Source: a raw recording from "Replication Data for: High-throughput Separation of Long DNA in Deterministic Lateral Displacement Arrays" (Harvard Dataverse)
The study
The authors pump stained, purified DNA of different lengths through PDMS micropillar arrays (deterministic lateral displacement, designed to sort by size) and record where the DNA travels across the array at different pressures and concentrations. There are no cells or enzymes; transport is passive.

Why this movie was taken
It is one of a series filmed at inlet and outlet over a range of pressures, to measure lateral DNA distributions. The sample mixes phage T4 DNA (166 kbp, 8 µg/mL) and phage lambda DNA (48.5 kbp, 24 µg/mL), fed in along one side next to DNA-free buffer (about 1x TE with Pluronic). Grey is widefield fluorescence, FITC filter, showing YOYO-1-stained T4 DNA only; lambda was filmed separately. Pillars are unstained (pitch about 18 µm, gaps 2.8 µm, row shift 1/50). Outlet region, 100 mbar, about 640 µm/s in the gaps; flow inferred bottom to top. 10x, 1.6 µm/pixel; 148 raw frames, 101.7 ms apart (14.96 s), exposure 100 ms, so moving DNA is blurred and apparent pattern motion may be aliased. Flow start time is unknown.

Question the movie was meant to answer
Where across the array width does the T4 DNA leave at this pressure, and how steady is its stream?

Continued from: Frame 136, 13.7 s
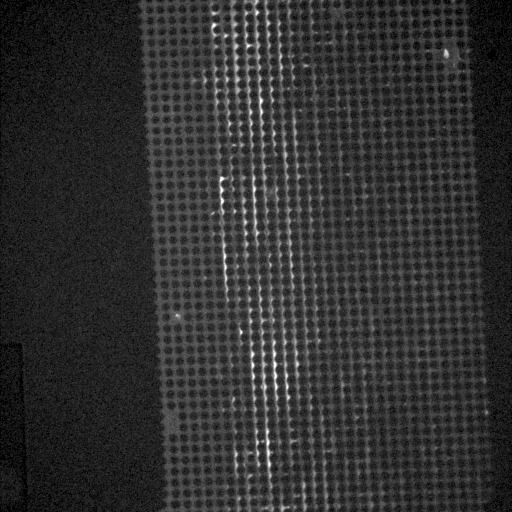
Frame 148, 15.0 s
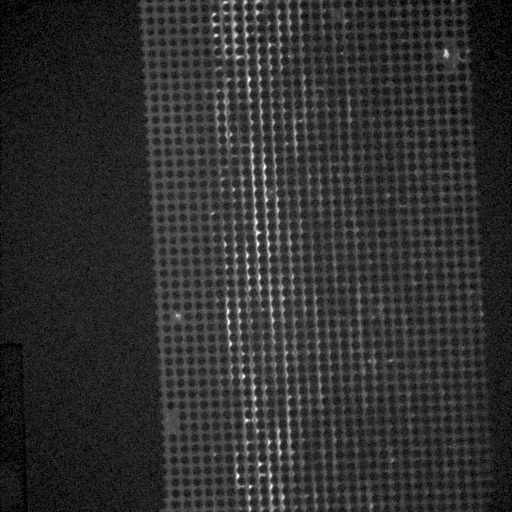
The T4 stream ends the movie still broad and still changing. DNA now leaves through about six or seven lanes, from just over a fifth to somewhat over two-fifths of the way across. The sparse, inward-shifted supply noted at 13.7 s was brief: denser loads followed in lanes near a third of the width, advancing at roughly 450–600 µm/s, and a minority moved faintly in lanes out to about three-fifths.

The suspected snagging pillar now has better support. The delayed outer parcel moved on, but signal remained there and curled around the pillar at 14.1 s. It faded, brightened as a hook at 14.6 s, then left, suggesting repeated brief capture. The small spot near it is unchanged, so it is stuck rather than exchanging. The faint straggler beyond the outer edge has slowed to about 70 µm/s and now stretches sideways behind a pillar toward the next lane inward, perhaps beginning to slip across.

Over 15 s, T4 therefore kept a main exit around a quarter to a third of the way across, while single lanes changed within tenths of a second and total load and width rose and fell over seconds, probably through upstream feeding or collective motion. Without lambda in the same view, separation cannot be judged directly.

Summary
The array sorts long DNA passively. Pillars should bump large coils along the tilted lattice, while smaller or stretched molecules follow the flow more closely. T4 DNA was already streaming at 0 s and kept to the left-centre part of the array. Its load rose and fell on two time scales. Single lanes changed within tenths of a second. More slowly, the total entering grew by about two-thirds by 2.5 s while the stream's outer edge crept toward the left wall; between about 3.3 and 3.7 s the feed suddenly halved and moved inward. The same sequence left at the outlet about 1.3 s later. A narrow supply followed (two main lanes at 6.7 s), the load reached its minimum near 10 s, and the stream broadened again, mostly inward, to the end. Main loads advanced at about 400–670 µm/s, mostly 500–600, close to the flow speed, and kept their lanes, so most of the lateral pattern arose upstream. Faint stragglers beyond the outer edge moved more slowly, some below 100 µm/s. Some DNA was briefly held on pillars without visibly blocking the stream.

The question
This movie answers the question largely. Exit position is clear: most T4 leaves about a quarter to a third of the way across from the left wall, with excursions from about an eighth (4.8 s) to two-fifths or slightly more (15.0 s). The zone is stable, but the stream within it is not. T4 signal leaving varied about threefold (greatest near 4 s, least near 10 s), and exit was through four main lanes at 3.5 s, mostly two at 6.7 s, and six or seven at 15.0 s. Fifteen seconds cannot show longer drift, and brightness does not count molecules. The cause lies mostly out of view. Lambda is unseen here; in the separate lambda recording at this pressure it is centred near three-fifths of the width and overlaps the T4 zone, so T4 appears displaced toward the left wall but not cleanly separated.

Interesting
1. One pillar at mid-array holds DNA again and again: signal marks it in about two-thirds of frames, and it curls around the pillar at 14.1 s. An inner gap is marked at 2.4, 3.5, 10.6 and 15.0 s. A nearby outer spot never changes and is probably stuck DNA. Sticky or damaged pillars may hook T4. I am confident about recurrence, less about cause. High-magnification, short-exposure imaging, and varied Pluronic coating, would test it.

2. The stream is generally widest when its total load is greatest, and the first wide passage built up over about two seconds and ended abruptly. Elastic, wave-like motion of long coils could do this, but DNA waves in other pillar arrays were seen at 400 µg/mL lambda [PMC10893274], over ten times the DNA here; an uneven feed is as likely. Simultaneous inlet and outlet filming, and dilution at equal viscosity, would help.

3. Stragglers in the outermost lanes slow down, sit against the pillars on the inner side of their lanes, and end in sideways links. They could be snagging, or slipping one lane inward as flow-following molecules should. Others travel near half the width at 11.8 s and may be stretched, broken or dispersed. Single-molecule tracking would show whether slow ones complete the slip, and sizing the inner fraction would test for fragments.

